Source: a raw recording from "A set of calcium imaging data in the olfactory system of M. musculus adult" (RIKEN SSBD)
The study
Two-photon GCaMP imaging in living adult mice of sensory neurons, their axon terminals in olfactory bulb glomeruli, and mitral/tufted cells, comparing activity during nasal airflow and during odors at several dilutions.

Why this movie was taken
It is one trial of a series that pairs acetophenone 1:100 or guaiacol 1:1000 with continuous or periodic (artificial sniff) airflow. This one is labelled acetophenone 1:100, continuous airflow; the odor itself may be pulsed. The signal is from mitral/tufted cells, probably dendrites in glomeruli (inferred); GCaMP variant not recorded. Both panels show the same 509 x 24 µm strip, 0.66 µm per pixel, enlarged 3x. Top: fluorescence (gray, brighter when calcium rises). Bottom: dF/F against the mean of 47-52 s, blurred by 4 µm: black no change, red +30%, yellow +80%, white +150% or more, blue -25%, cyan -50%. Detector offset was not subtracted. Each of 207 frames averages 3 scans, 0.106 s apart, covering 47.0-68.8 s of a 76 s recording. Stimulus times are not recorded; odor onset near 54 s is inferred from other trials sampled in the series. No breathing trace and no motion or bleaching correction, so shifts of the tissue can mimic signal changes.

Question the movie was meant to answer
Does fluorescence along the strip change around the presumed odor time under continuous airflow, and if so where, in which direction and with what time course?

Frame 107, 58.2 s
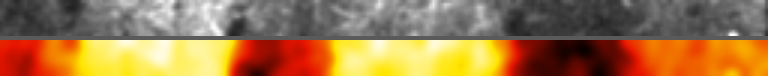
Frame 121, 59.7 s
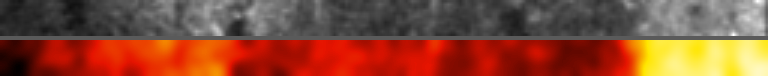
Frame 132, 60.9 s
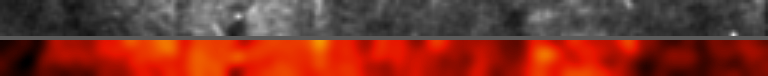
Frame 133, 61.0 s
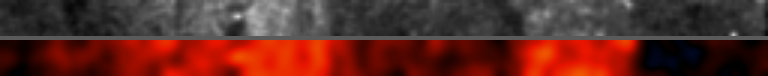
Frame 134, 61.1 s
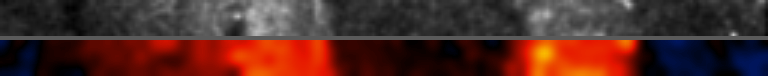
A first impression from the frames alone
Territories that ignore the fast pulses build a slow plateau that outlasts them, so the activity map inverts at the end of the train. Frames: from 54.9 to about 57 s both stretches stay near baseline between strongly cycling units. By 59.7-60.9 s they are clearly raised. At 61.1-61.5 s they remain at about 32-40% (notes) while the middle and strip-end units are at or below baseline. Their borders lie where the cycling units end, so the two patterns tile the tissue almost complementarily. Inference: these may be glomeruli with slow or weakly tuned input, intraglomerular recurrent excitation, or release from inhibition as the pulsed units adapt. Scattered light cannot produce a plateau that outlasts its source. A focus change is a real rival, because fine detail appears in the same stretches during the rise.

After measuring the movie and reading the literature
A quiet patch brightens after one odor ends
In one field of a mouse's smell center, a patch that gave only a brief blip during acetophenone pulses was about a third brighter once the pulses ended in 3 of 3 trials (cleanly after the end in 2, starting slightly before it in 1), whereas in 3 of 3 guaiacol trials it was strongly driven and then dimmed; the cause is untested.

The limits come first. Blank air, axial shift, varied train length and sensory-input imaging are all missing, so cause and mechanism are untested. Everything rests on six trials of one field, and odor is confounded with dilution and file order.

The first reader saw two stretches rise slowly beside pulsing neighbours and stay up after the pulses ended. The raised level is real. In movie 129 the bright-patch stretch (B) and the stretch beside the end unit (D) stand at 32% and 35% at 61.2-62.4 s, with the middle unit at 0% and the end unit at -9%.

They are not one phenomenon. D gives an ON blip, stays low, then steps up: +24, +24 and +34% across the end of the train in three of three acetophenone trials, against at most 4% in baseline windows; the gray panel agrees. In two trials half-rise follows the last pulse by 0.5-0.7 s; in 129 it precedes it by 0.4 s. D is thus best read as an OFF response, with 129 as an imperfect case. It stays raised to the end of the excerpt, about 8 s; recovery is unseen in 130 and 132.

In three of three guaiacol trials the same stretch is strongly driven, then falls below baseline, which argues against a drift fixed to trial time. The brightened pattern repeats across acetophenone trials (0.90). Focus is well controlled in 130, where neighbours keep their texture while D changes. It is not in 132, where the middle unit's texture also changes.

B is weaker. Its core dips about 12% early and later rises in three of three, suggesting inhibition then release, but it has no clear step, and its large ramp occurs in one of three. That trial carries a shared hump near 65 s, strongest in pulsing unit A. The inverted map holds on the right side in two of three trials and nowhere completely.

Release from inhibition or rebound is plausible, as is a changing input while odor clears: small pulses persist in the middle unit for about 2.5 s in 132. D never drops clearly below baseline under acetophenone although it can after guaiacol, which counts against simple suppression and rebound.

OFF responses in mitral cells (PMC4219419), in juxtaglomerular neurons, and decrement-sensitive M/T cells are published; the source paper could not be read. What is left is modest: one glomerulus-sized patch that is ON for one stimulus and OFF for another.

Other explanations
Focus or tissue shift (D about 12%; the 129 late hump about 25%). For: fine detail appears in D; texture of C and B changes in 132; no recovery within the clip in 130 and 132. Against: lateral shift at most 0.45 decoded px in acetophenone movies; C and E texture kept in 130; same D pattern in 3 of 3; opposite sign in 3 of 3 guaiacol trials. Axial motion unmeasured; the bright-spot fiducial failed.

Residual odor at low dose exciting a sensitive D glomerulus that was adapted, antagonized or inhibited at full dose (about 30%). For: C shows small pulses for about 2.5 s after the train in 132. Against: D outlasts these by about 5 s and is mostly tonic (pulse amplitude 10.7% post, 5.4% late, 8.4% baseline). The 10.7% value slightly favours some sniffed odor early on.

Sensory-neuron OFF or disinhibition inherited by M/T cells (about 20%, overlapping): no input channel.

Slow recurrent build-up with the train (about 12% for D, 35% for B). For: ramps in 129, a small one in D of 130 (7 to 12%). Against for D: 1% until the end in 132.

Session-time, dilution or carry-over effects instead of odor identity: open, because odor is confounded with file order and dilution.

Scattered light: excluded as the source of the post-train level, since C and E are down; contributes to B's 5-7% pulsing.

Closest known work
Nearest: PMC4219419 (passages opened): mitral cells 'occasionally showed off-responses', citing Davison and Katz 2007 and Kato et al. 2012; none in almost 1000 external tufted cell-odor pairs. Same: output-cell OFF responses by calcium imaging. Left as new: only that here a whole patch, one in one field, does it for one odor and is ON for another.
PMC3578271 (opened): juxtaglomerular neurons with OFF responses whose latency scales with stimulus duration. Differs: interneuron somata, transient; duration varied, which is the test missing here.
PMC6397952 (opened): a subset of M/T cells responds to concentration decrements. Differs: awake, spikes, single sniffs.
PMC8059884 (opened): glutamate onto M/T dendrites shows slow facilitation, suppression and slow return after offset, varying by glomerulus and odor. Covers B's ramp; the passages read do not describe a silent-then-OFF glomerulus.
PMC3610170 (opened): apparent offset responses in awake mice come from sniff bursts; a caution, less likely if airflow was imposed as labelled.
PMC8127944 (opened): mentions rebound in tufted cells after inhibition.
PMC7335155 (opened): odor antagonism in sensory neurons; possible mechanism.
PMC11908152 (opened): no match for offset terms.

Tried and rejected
B and D as one class: rejected by timing and by the step test. Full inversion: rejected (A up in 129; -0.11 in 132). Duplicate frames and saturation: none, and under 0.1% of gray pixels. Bright spot as focus fiducial: failed, a different spot in each movie. D's acetophenone pattern against its guaiacol-driven pattern: only 0.53, so not shown to be the same processes. Borders: D/E coincides (637 vs 637 in 129), C/D differs by 17-21 px, so tiling is not exact.
Could processing have produced it? The colour map, baseline choice and averaging: no, the gray panel gives the same step. Offset was not subtracted and gray is display-scaled, so true size is unknown. Averaging three scans and smoothing blur timing by roughly 0.1 s (0.6 s for the boxcar half-rises), not enough to create the step but enough to make half-rise times approximate. Excerpting at 68.8 s hides the recovery. A narrow single plane cannot exclude axial motion.

